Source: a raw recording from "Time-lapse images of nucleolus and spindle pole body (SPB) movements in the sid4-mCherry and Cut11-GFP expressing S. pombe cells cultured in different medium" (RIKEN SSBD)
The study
Live Schizosaccharomyces pombe expressing Cut11-GFP and, according to the archive, Sid4-mCherry were grown in five media and filmed to study how nutrients affect movements in the nucleus. Each medium was imaged on a single day.

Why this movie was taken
It is one of several fields in YEA rich medium with 3% glucose, taken here as the reference. It was not chosen for any event. Green (488 nm) is Cut11-GFP, marking the nuclear envelope. Magenta (561 nm, about 5 s after green) is a red marker of uncertain identity: listed as Sid4-mCherry (SPB), but the dataset is named "nucleolus" and the body is about 1 µm wide, so it is probably nucleolar (inference). Overlap is white; cell bodies are faint background. Single panel, 61 frames 30 s apart, 0 to 30 min; 0.16 µm per pixel, field about 82 µm wide. Each frame is a maximum projection of 41 planes 0.2 µm apart, lightly smoothed, with fixed contrast and no bleaching or drift correction; envelopes can look like mottled discs. Twelve wholly black frames are missing files. No stimulus is recorded; temperature is unknown.

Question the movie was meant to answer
How, if at all, do the nuclear envelope and the red-marked body move or change over 30 min in this medium?

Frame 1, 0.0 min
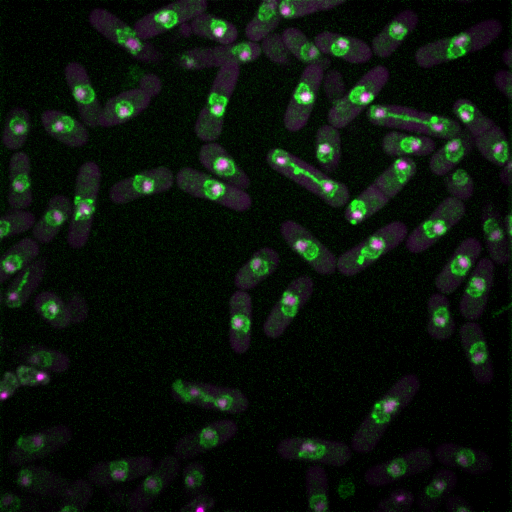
Fission yeast keep the nuclear envelope intact through mitosis, so the nucleus must stretch and divide as a closed compartment. Cut11-GFP, a transmembrane nucleoporin, traces that envelope through its pores; in other work Cut11 also joins the SPB during mitosis (PMC5981266). In interphase, microtubules attached to the envelope, including at the SPB, push against the cell ends and keep the nucleus near mid-cell, and the nucleolus typically fills the side facing away from the SPB. With no stimulus recorded, this movie probes the baseline motion of envelope and red-marked body in rich medium.

The population is asynchronous. Most cells are in interphase, each with one roughly central nucleus carrying a single red-marked body, usually off-centre. That body is broad and lies within the envelope outline, which suits a nucleolus better than a compact SPB, though projection hides its depth. Two long cells are in late anaphase: a thin Cut11-lined bridge still joins daughter nuclei near opposite ends, and each daughter already holds a red body. A third, at the left edge, shows one daughter and its bridge; the other daughter is not visible. A lower-middle nucleus is earlier in anaphase, already drawn out with two red bodies about 5 µm apart. A nearby pair with a faint boundary between them, probably a septum, has finished nuclear division. Several other envelopes carry bright Cut11 knots or protrusions, perhaps folded surplus membrane or clustered protein; their cause is unknown.

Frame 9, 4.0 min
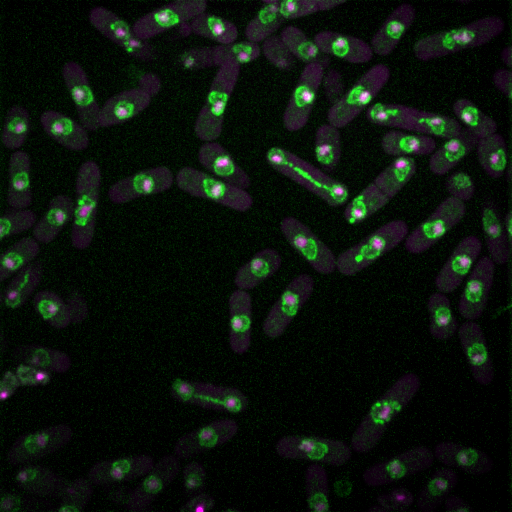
Spindle elongation, probably in anaphase B, is driving several closed nuclei apart, and one pair has now lost its connection. In the upper late-anaphase cell, the Cut11 bridge has a gap by 1.5 min. The stubs then shorten toward their nuclei, which move back together by about 1 µm, as expected if the bridge opened and the spindle stopped holding the daughters apart. In other work, pores are dismantled in the bridge midregion, the envelope then breaks down there, and this in turn triggers spindle disassembly (PMC11148042), so the first gap could be pore loss before scission.

The central cell keeps its bridge while its nuclei separate from about 9 to 11 µm, and the left-edge bridge also holds. The lower-middle nucleus completes its dumbbell, its red bodies spreading from about 5 to 8 µm, or 0.8 µm/min. At upper left, a lumpy nucleus also divides: its single red mass stretches and becomes two by 3.5 to 4.0 min, each in its own envelope lobe. Red material is drawn into both ends of these nuclei, compatible with nucleolar division but also with separating SPBs. Interphase nuclei mostly stay put, so large displacements here belong to mitosis.

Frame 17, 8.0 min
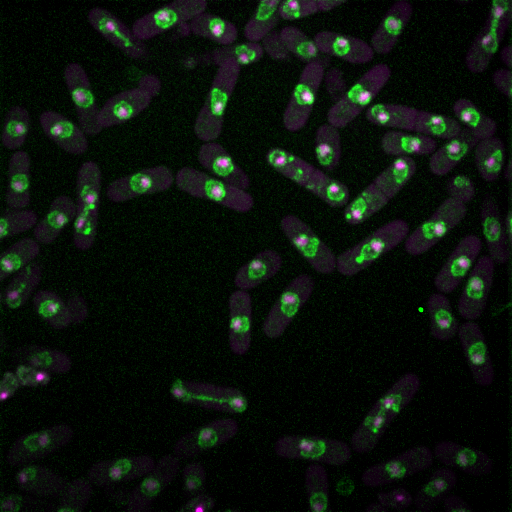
Several closed nuclei are finishing division while others begin to stretch. In the central late-anaphase cell, the Cut11 bridge becomes beaded, has a clear gap by 5.5 min, and by 8.0 min is scattered fragments between rounded daughters. The daughters drift back from about 11.2 to 10.5 µm, suggesting the spindle no longer holds them apart. The fragments are probably leftover bridge membrane or pore clusters; scission itself is unresolved. The left-edge bridge breaks up from about 6.0 min and its stub shortens. The earlier severed pair has almost lost its stubs, probably absorbed into the daughter envelopes, and a septum now crosses that cell, so cytokinesis follows nuclear division within minutes; another begins to show in the central cell.

The lower-middle dumbbell keeps its bridge as its daughters spread from about 8 to 9.5 µm. Near the lower right, a knobby nucleus elongates and then forms two lobes; its red signal stretches into a streak before appearing in both, favouring nucleolar material over compact SPBs. A left-hand nucleus, equally knobby beforehand, also becomes two-lobed, and one at upper right becomes a dumbbell, though that whole cell swings. The upper-left nucleus goes on dividing: its second daughter and red body fade by about 6.0 min, probably because the cell dips out of the imaged depth, leaving one daughter with a lengthening bridge. Interphase nuclei barely move.

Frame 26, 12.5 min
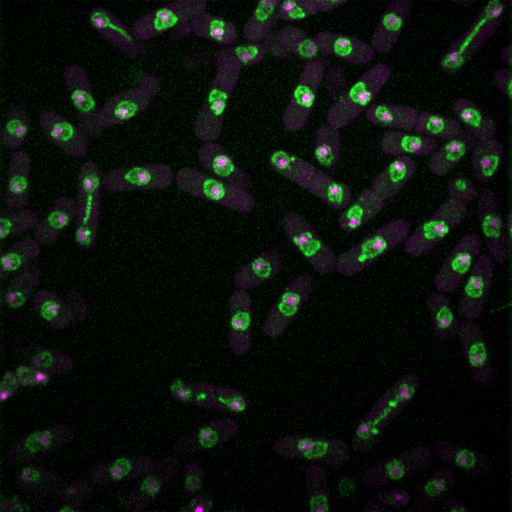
Anaphase B spindles drive three more closed nuclei apart, while the lower-middle late-anaphase nucleus loses its bridge. The left-hand daughters separate from about 4 to 8 µm, the lower-right pair from 4 to 8.5 µm and the upper-right pair from 5 to 10 µm, all near 1 µm/min. This probably reflects interpolar microtubules sliding at the spindle midzone. The two-lobed nuclei thus become distant daughters on a thin envelope tether, each keeping a red body. Knots along the lower-right tether may be clustered pores or surplus membrane.

The lower-middle bridge is still nearly continuous at 11.0 min but reduced to stubs and a fragment by 12.5 min, with its daughters moving back by about 0.5 to 1 µm. This third recoil strengthens the link between bridge loss and the end of outward force. In the central cell, most bridge fragments have faded and the septum between the daughters is clear.

The upper-left daughter moves toward its cell end on a straight bridge reaching about 6 µm from its red body, as in the other anaphase B cells, although its sister remains out of view. At the left edge, the visible daughter absorbs its bridge stub and rounds up by about 9.5 min. Interphase nuclei hardly move.

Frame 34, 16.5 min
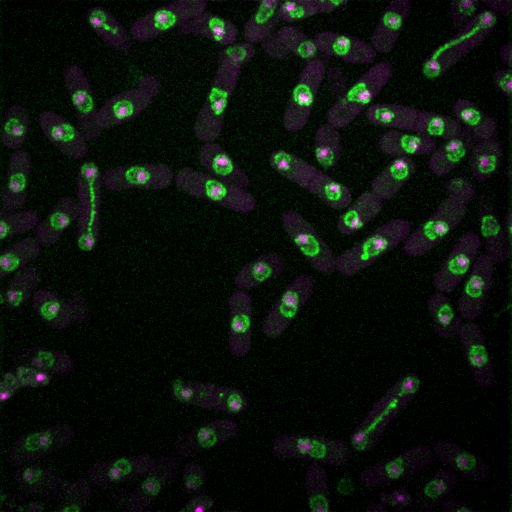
Anaphase B continues in three cells, stretching each closed nucleus to about 11 to 12 µm between daughters, so all three now span much of their cell. The left and lower-right pairs gain about 3 µm, while the upper-right pair gains only about 1 µm and its Cut11 bridge bows. The spindle there may be buckling as the daughters near the cell ends, although that cell also swings. In the lower-right cell, the knot beside the lower daughter joins the tether by about 14.0 min, suggesting that surplus membrane is drawn into it, but the large knot near the upper daughter persists.

The upper-left nucleus loses its bridge: a gap opens at about 14.5 to 15.0 min, and the stub shortens toward the visible daughter, as in the other divisions. In the lower-middle severed pair, the daughters round up, move in to about 8 µm and lose most bridge fragments. The sister cells that had a septum at the start now round their new ends and part from about 12.5 to 15.0 min, completing cell separation.

Right of centre, an interphase nucleus with a persistent knot sends out a thin Cut11-lined process from its opposite side at 14.5 min. It is shorter at 15.0 and gone by 16.0 min, probably reflecting brief microtubule force on the envelope. The nucleus and its red body barely move.

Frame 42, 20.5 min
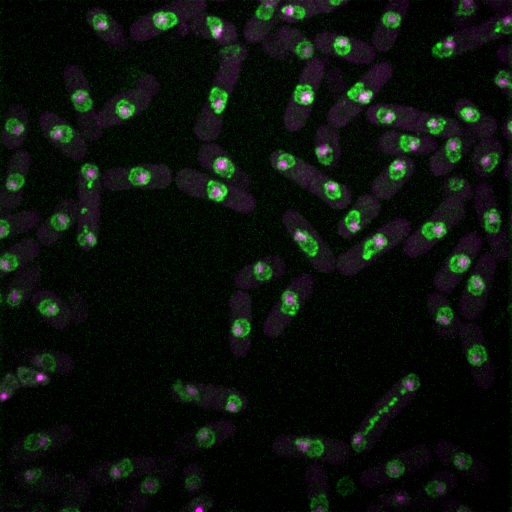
Spindle elongation is ending in the three late-anaphase cells, and two of them lose their envelope bridges. In the upper-right cell, the bowed Cut11 bridge has a gap by 17.0 min. Its stubs shorten within about 2 min into knots on the daughters, which close from about 11.5 to 10 µm, although the cell is also swinging. The left-hand bridge becomes beaded by 18.5 to 19.0 min and is only fragments by 20.5, with its daughters slightly closer. These two breaks are again followed by inward movement, consistent with spindle disassembly.

The lower-right daughters gain less than 1 µm, reaching about 12.5 µm, so elongation is nearly finished. The large knot on their tether flattens into it by about 18.5 min, as if its membrane were taken up. The tether is then a row of beads, probably pores clustering or being lost along thinned membrane; scission cannot be judged from Cut11 alone. A faint septum appears across this cell by 20.5 min.

In the lower-middle severed pair, the last bridge fragments vanish. The upper-left nucleus absorbs the stub of its broken bridge and rounds up by about 19.0 min. Interphase nuclei and their red bodies largely hold position.

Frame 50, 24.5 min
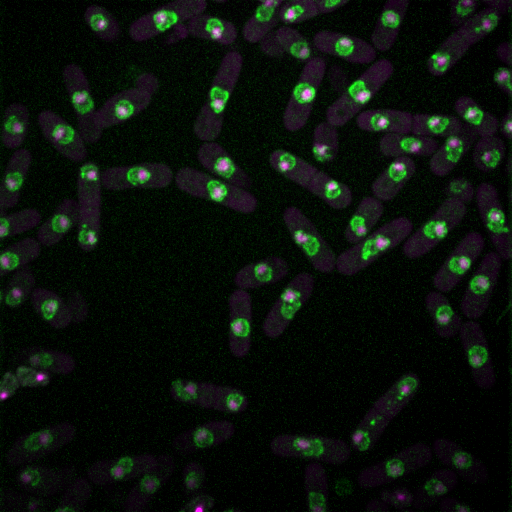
The last of the late-anaphase cells gives up its envelope bridge, so outward spindle force has probably ended in every division followed so far. In the lower-right cell, the beaded Cut11 tether opens clear gaps by 22.0 min and is reduced to scattered fragments by 24.5. The daughters round up and move back from about 12.5 to 11 µm, the sixth such recoil measured. Gaps in Cut11 could still precede membrane scission, but the recoil suggests the spindle is disassembling. The left-hand daughters lose their remaining mid-cell fragments, close by under 1 µm, and are divided by a septum from about 23.0 min. The sisters from the first severed cell part by about 24.5 min.

Near the right edge, an interphase nucleus grows a short Cut11-lined protrusion from about 22.0 min. It is still there at 24.5, outlasting the earlier transient process. Microtubule force or surplus membrane could be responsible. Of two mid-field nuclei with the red body in one lobe, one has had this shape since the start. The other, smooth until about 22.0 min, becomes knobby by 24.5, as the left and lower-right nuclei were before they divided, so it may be entering mitosis. Most other interphase nuclei hold position.

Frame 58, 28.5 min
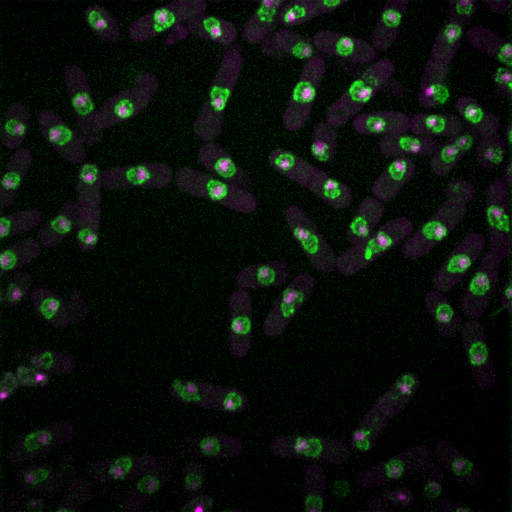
A new closed mitosis begins as the earlier divisions settle. In the upper-right cluster, a nucleus becomes lumpy at 25.0 to 26.5 min, elongates by 27.0, and forms a dumbbell by 28.0; at 28.5 its lobes lie about 3 µm apart. Spindle elongation inside the intact envelope probably drives this. Its red signal also stretches and reaches both lobes, again favouring nucleolar material over compact SPBs. The lower mid-field nucleus may be next: its envelope stays strongly knobby and irregular, still with one red body. In other work, fission yeast expand the envelope at mitotic entry (PMC4728079), so such knobs could be new membrane not yet stretched by a spindle.

The lower-right daughters lose nearly all their bridge fragments but stay about 11 µm apart, so recoil has largely finished. The upper-right daughters, now divided by a septum, also keep their spacing while their cell swings; the red body appearing outside one envelope there probably reflects movement between the two exposures.

The interphase nucleus right of centre keeps a compact, bright Cut11 knob, and the right-edge protrusion persists as knots, suggesting stable local membrane or pore accumulation. The other two-lobed mid-field nucleus keeps its shape without dividing.

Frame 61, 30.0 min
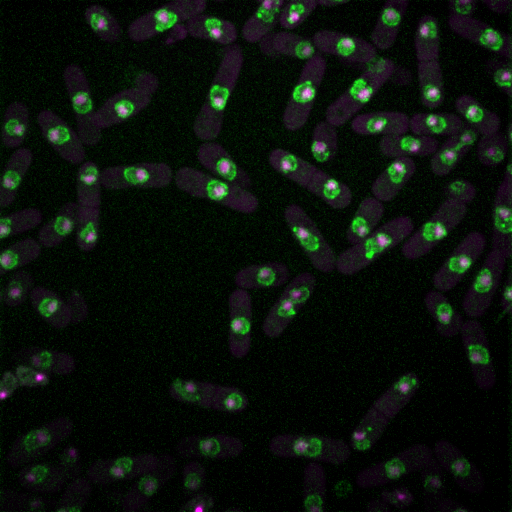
Two closed mitoses are now elongating, so division begins afresh in this asynchronous population while earlier daughters settle. In the upper-right cluster, the dumbbell's lobes spread from about 3 to 4.3 µm, and a narrow Cut11-lined bridge forms between them. That rate, near 0.8 to 0.9 µm/min, matches the earlier spindle-driven separations. Below mid-field, the nucleus whose envelope had turned knobby stretches at 29.0 min and becomes clearly two-lobed by 30.0, with centres about 3 µm apart. Its red signal draws out and ends in both lobes, as expected if nucleolar material is being partitioned. A knobby envelope thus preceded elongation in both new divisions.

The upper-right and lower-right daughters keep their spacing. In the swinging upper-right cell, the red body alternates between inside and outside the envelope, supporting motion between exposures rather than nuclear exit. The knob right of centre persists. Most interphase nuclei have shifted by only about 1 µm since the start, part of it from whole-cell movement, so the large displacements over 30 min came mainly from mitosis.

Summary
Fission yeast divide their nucleus inside an envelope that stays closed almost to the end, so the spindle must stretch that compartment into two. In this asynchronous population, eight divisions reached late anaphase or its end; in two of them, at the upper left and left edge, only one daughter stayed in view. Daughter nuclei moved apart at about 0.7 to 1.2 µm/min, reaching roughly 9.5 to 12.5 µm on thin Cut11-lined bridges. The bridges often became beaded, then showed gaps or broke up at about 1.5, 5.5, 6, 12.5, 14.5, 17, 19 and 22 min. In the six measurable pairs, daughters then rounded up and moved back by about 0.5 to 2 µm, probably because the spindle disassembled. Stubs and fragments faded over minutes, septa appeared in several cells, and two pairs of sister cells parted. Two further nuclei began dividing at about 27 to 30 min, after their envelopes turned knobby. Red-marked material stretched and entered both daughters. Most other nuclei kept their position, with one red body each. A few extended protrusions or stayed two-lobed, presumably through microtubule force or surplus membrane.

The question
The movie answers this partly. Interphase envelopes and red bodies barely change position over 30 min (typically about 1 µm or less; compare 0.0, 16.5 and 30.0 min), whereas mitosis moves both by many micrometres (8.0 to 24.5 min). The red body usually stays within or at the envelope and is shared between daughters as a stretched streak. This, with its breadth, favours nucleolus over SPB but does not prove it. Fine interphase motion remains unresolved: projection hides depth, the channels are about 5 s apart, and some whole cells swing. One field without other media cannot show a nutrient effect, and the few divisions do not give firm rates.

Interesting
1. Daughter nuclei move inward after Cut11 bridge loss. In other work, pore removal at the midregion opens the envelope and triggers spindle disassembly (PMC11148042), so outward force may end there; microtubules repositioning the nuclei could also contribute. The recoil is fairly certain, its cause moderately so. Test: image tubulin with a luminal or membrane marker, which would also separate pore loss from scission.

2. The lower-right nucleus lost its knots into the tether as this lengthened (12.5 to 18.5 min), while an interphase nucleus kept a bright knob. Knots could store membrane for division, or be pore clusters. Confidence is low. Test: co-image a lipid marker and another nucleoporin, then block lipid synthesis.

3. At least four nuclei had knobby envelopes for several minutes before elongating (left and lower right before 6 min; two more from about 24 min), whereas a smooth two-lobed nucleus kept its shape for 30 min without dividing. Envelope growth at mitotic entry (PMC4728079) could make slack before the spindle stretches it. Confidence is moderate for the link and low for the cause, since projection could mimic knobs. Test: follow 3D envelope area with verified nucleolar, SPB and cell-cycle markers.

